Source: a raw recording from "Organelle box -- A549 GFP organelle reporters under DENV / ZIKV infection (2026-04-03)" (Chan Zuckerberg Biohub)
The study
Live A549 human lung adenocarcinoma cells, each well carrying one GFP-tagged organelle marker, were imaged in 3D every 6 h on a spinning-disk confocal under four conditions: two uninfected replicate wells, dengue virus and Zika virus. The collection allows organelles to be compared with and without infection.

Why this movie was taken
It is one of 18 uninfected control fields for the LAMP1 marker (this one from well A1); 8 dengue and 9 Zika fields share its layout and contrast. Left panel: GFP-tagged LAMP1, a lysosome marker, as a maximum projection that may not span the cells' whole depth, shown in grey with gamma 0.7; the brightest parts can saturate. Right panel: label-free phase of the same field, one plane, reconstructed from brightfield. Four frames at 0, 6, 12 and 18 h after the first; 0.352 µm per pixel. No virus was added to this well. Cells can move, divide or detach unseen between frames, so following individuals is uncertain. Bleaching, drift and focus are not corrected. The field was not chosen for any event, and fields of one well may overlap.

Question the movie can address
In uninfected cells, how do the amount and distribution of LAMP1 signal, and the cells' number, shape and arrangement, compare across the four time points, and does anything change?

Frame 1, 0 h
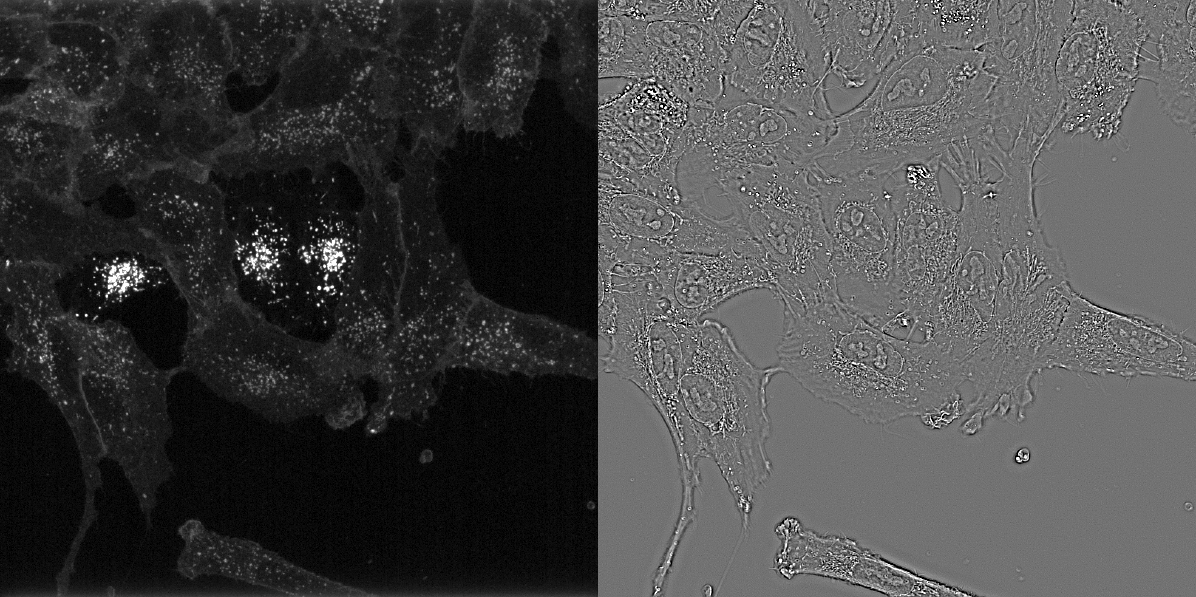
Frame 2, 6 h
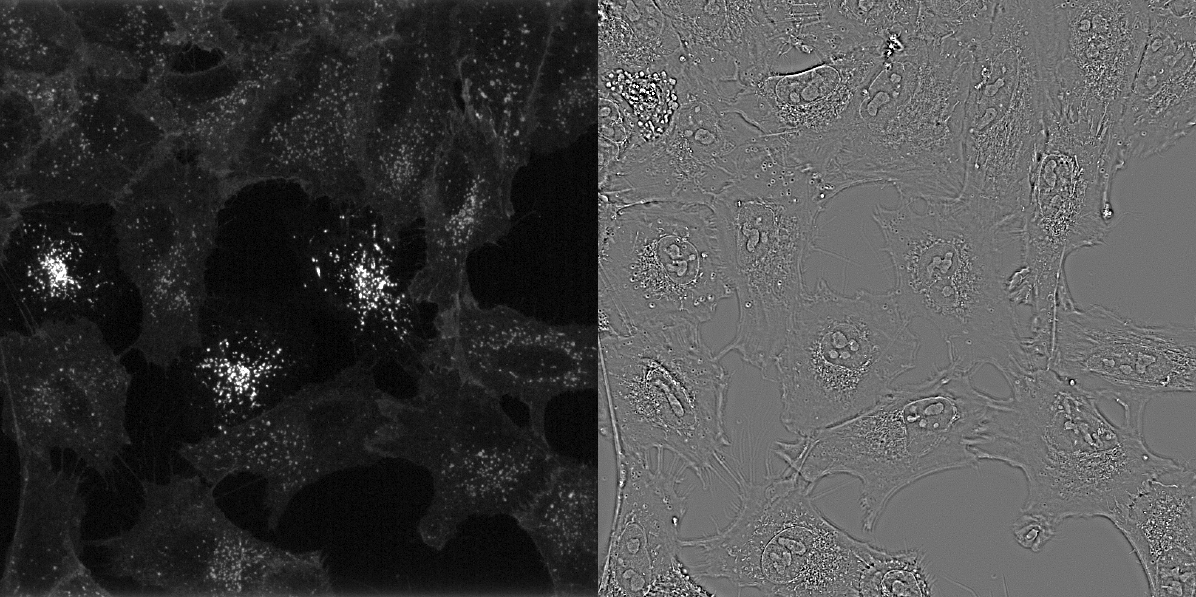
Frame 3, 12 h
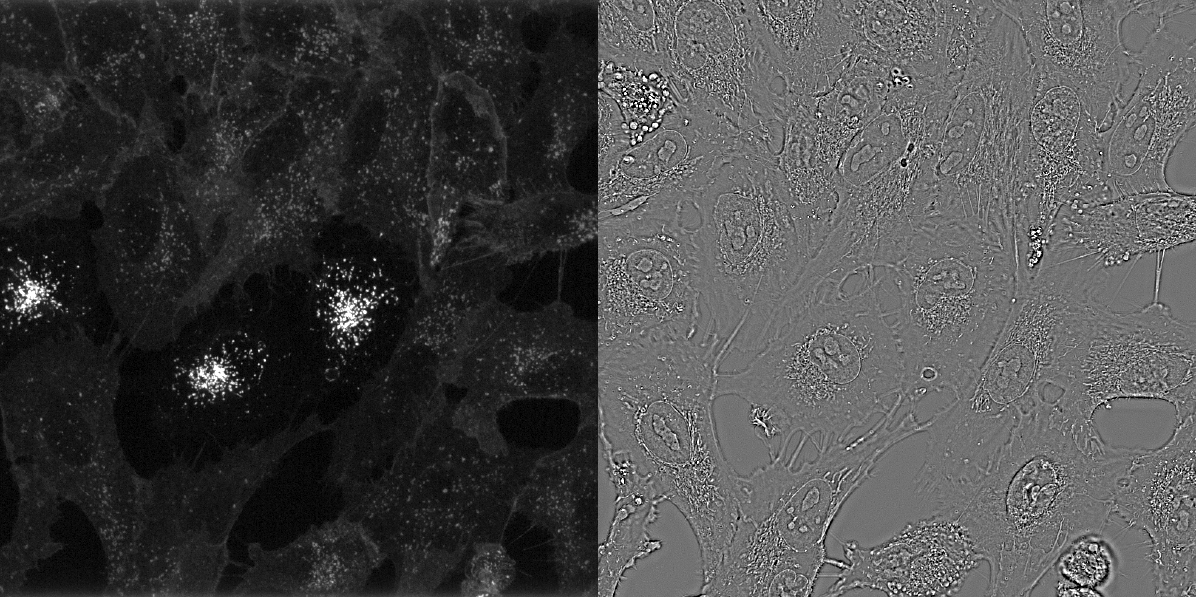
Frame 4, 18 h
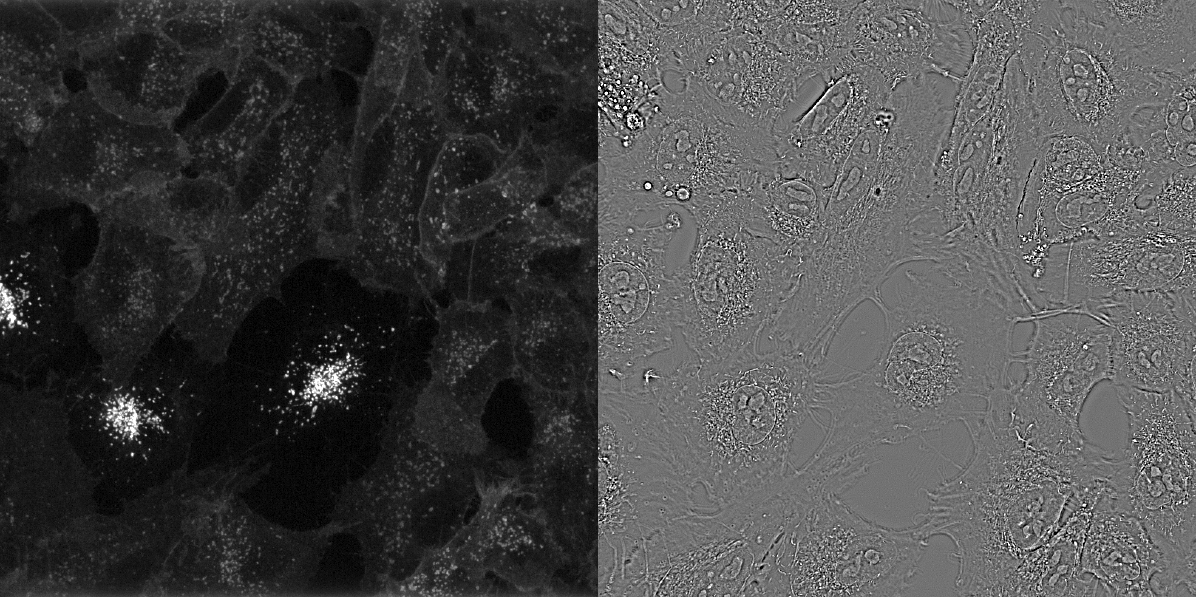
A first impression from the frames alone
Very bright lysosomes with almost no LAMP1 haze, stable over 18 h. In every frame these cell bodies and lamellae are nearly as dark as bare substrate, although phase shows cells there and their puncta are far brighter than any neighbour's. Every other cell shows the reverse: modest puncta over a haze that marks edges, ruffles and fibres. No intermediate cell is obvious. More reporter alone should raise both pools, so the two states suggest a difference in sorting (direct Golgi-to-lysosome delivery or fast surface retrieval), reporter product, tag topology or integration site. The two cells that were adjacent at 0 h could be sisters, which would fit an inherited state. The phenotype is seen; its cause is inference.

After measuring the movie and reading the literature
Rare cells: blazing lysosomes, little surface glow
In a line of lung cells carrying a glowing lysosome tag, at most 8 cells in six films have lysosomes several times brighter than their neighbours' with less of the faint glow that outlines other cells (clearest in the three cells of this film); the cause is untested and may be just a mixed cell line.

What cannot be tested comes first: one green channel of processed images cannot say whether the bright dots are GFP, whether the haze lies on the cell surface, or why cells differ. No paper or construct description exists.

LAMP1 sits mainly in lysosome membranes, with a small surface pool. Most cells here show modest dots over a haze that picks out edges, ruffles and fibres. Three cells do not. Their lysosomes, packed beside the nucleus, saturate the display, while their lamellae are almost as dark as bare substrate at every time point. On a linear scale their haze is 14.2, their neighbours' 36.2 and bare substrate 8.4: about one fifth, not zero. In an automated ring test, 10 of 10 measurements of these cells fall in the lowest 8% of their field.

Across six movies 23 of 565 cluster-frames, repeat views of at most 8 cells, form a bright group separated by a gap from the other 542. Main-movie clusters are at least 6-9 times the typical one. Ordinary clusters show more haze with more puncta (0.40), so more reporter alone does not account for the main-movie cells.

The pairing with low haze is weaker elsewhere. Hand-placed discs find it in A1_0, dengue and Zika fields, but the automated ring finds it in 5 of 7 A1_0 measurements, 1 of 1 dengue and 0 of 5 Zika. Two fields of well B1 have no such cells. It occurs without virus; whether infection or well matters is untested. Nor is the split into two states clean: some cells have little haze and only modest dots.

A mixed reporter line is the most economical account: a minority whose tagged product is delivered to, or retained in, lysosomes better than the majority's. The main rival is autofluorescent storage material in flat, reporter-poor cells; a stray cell from another tagged line is less likely. A processing halo is unlikely, because the dark areas stop at cell borders. In A1_0 one bright cell becomes two within 6 h, which allows a division and an inherited state, but none was seen and a newcomer is possible.

The nearest paper opened shows that LAMP1 travels largely through the plasma membrane and that disturbing sorting raises surface LAMP1 (PMC13193097). What remains new is descriptive: a few A549 reporter cells with the opposite balance. This is probably ordinary heterogeneity of a reporter line. Its use is a caution: one or two such cells could shift a field's mean LAMP1 intensity in infected-versus-control comparisons (inference). Sorting the bright cells, untagged parental cells and a second emission band would settle it.

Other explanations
1. Autofluorescent storage lysosomes in reporter-negative or reporter-poor, flat, senescent-like cells, about 22%. For: one green channel; several bright cells are large and flat; low haze is what a reporter-negative cell would show; reporter-poor cells exist (ZIKV_4 top, DENV_3 bottom left). Against: signal many times that of GFP puncta in many small dots; phase granules look ordinary; lamella above substrate, 14.2 vs 8.4 (autofluorescence could give this too). Untested: second emission band, untagged parent cells.
2. A cell state with the same reporter (direct Golgi delivery, faster surface retrieval, slower turnover), about 12%. For: such routes are in print. Against: must also raise the lysosomal signal at least 6-9x. No trafficking measured.
3. Stray cells of another tagged line, about 10%. For: six lines in the experiment, rare cells. Against: many scattered round dots rather than a Golgi ribbon, no cytosolic or nuclear haze.
4. Optics, projection or processing, about 5%. The dark areas follow cell borders and hazy neighbours stay hazy up to them. A projection that misses part of the depth could lower haze or puncta in some cells, but not plausibly both in opposite directions in the same flat cell over four frames.
5. More reporter alone: about 1%; ordinary clusters show haze rising with puncta (0.40) and main-movie bright cells break it.

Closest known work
Nearest opened: PMC13193097 (passages). Newly made LAMP1 travels mostly via the plasma membrane and AP-2 endocytosis; a direct LAMP-carrier route also exists; loss of AP-3 or Arl8b raises surface LAMP1. Same: the surface/lysosome balance of LAMP1 can shift. Differs: experimental depletion in HeLa and other lines. Left as new: only the descriptive fact that a few untreated or infected-well A549 LAMP1-GFP cells combine bright puncta and low haze.
PMC11809577 (passages): direct and indirect LAMP routes and a small plasma-membrane pool; mechanism, not heterogeneity.
PMC12393879 (passages): C-terminal GFP alters emerin's trafficking, including to lysosomes; another protein, not a difference between cells of one line.
PMC13303463 (search result only, not opened): lipofuscin granules, background for the autofluorescence rival.
No search hit described this phenotype; searches reached titles and abstracts only.

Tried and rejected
First hand discs were partly misplaced (some 'lamella' on neighbours, one 'bare' on a cell); redrawn on phase overlays, a check used. Some a check discs were also misplaced (a lamella at 63.4, bare at 24.5 and 30.2); medians reported with all discs kept. Ring haze in a check (35.6 bright, 40.9 ordinary) is inflated by glare; a check replaces it and is weaker outside the main movie. Mitosis of a bright ZIKV_4 cell at 18 h rejected: phase shows no clear rounding. Sisters in the main movie: adjacency at 0 h only. Bleaching: ordinary puncta medians fall somewhat (main 63 to 47) while bright cells do not, but clipping prevents comparison. Of 18 control fields, only 4 were examined.

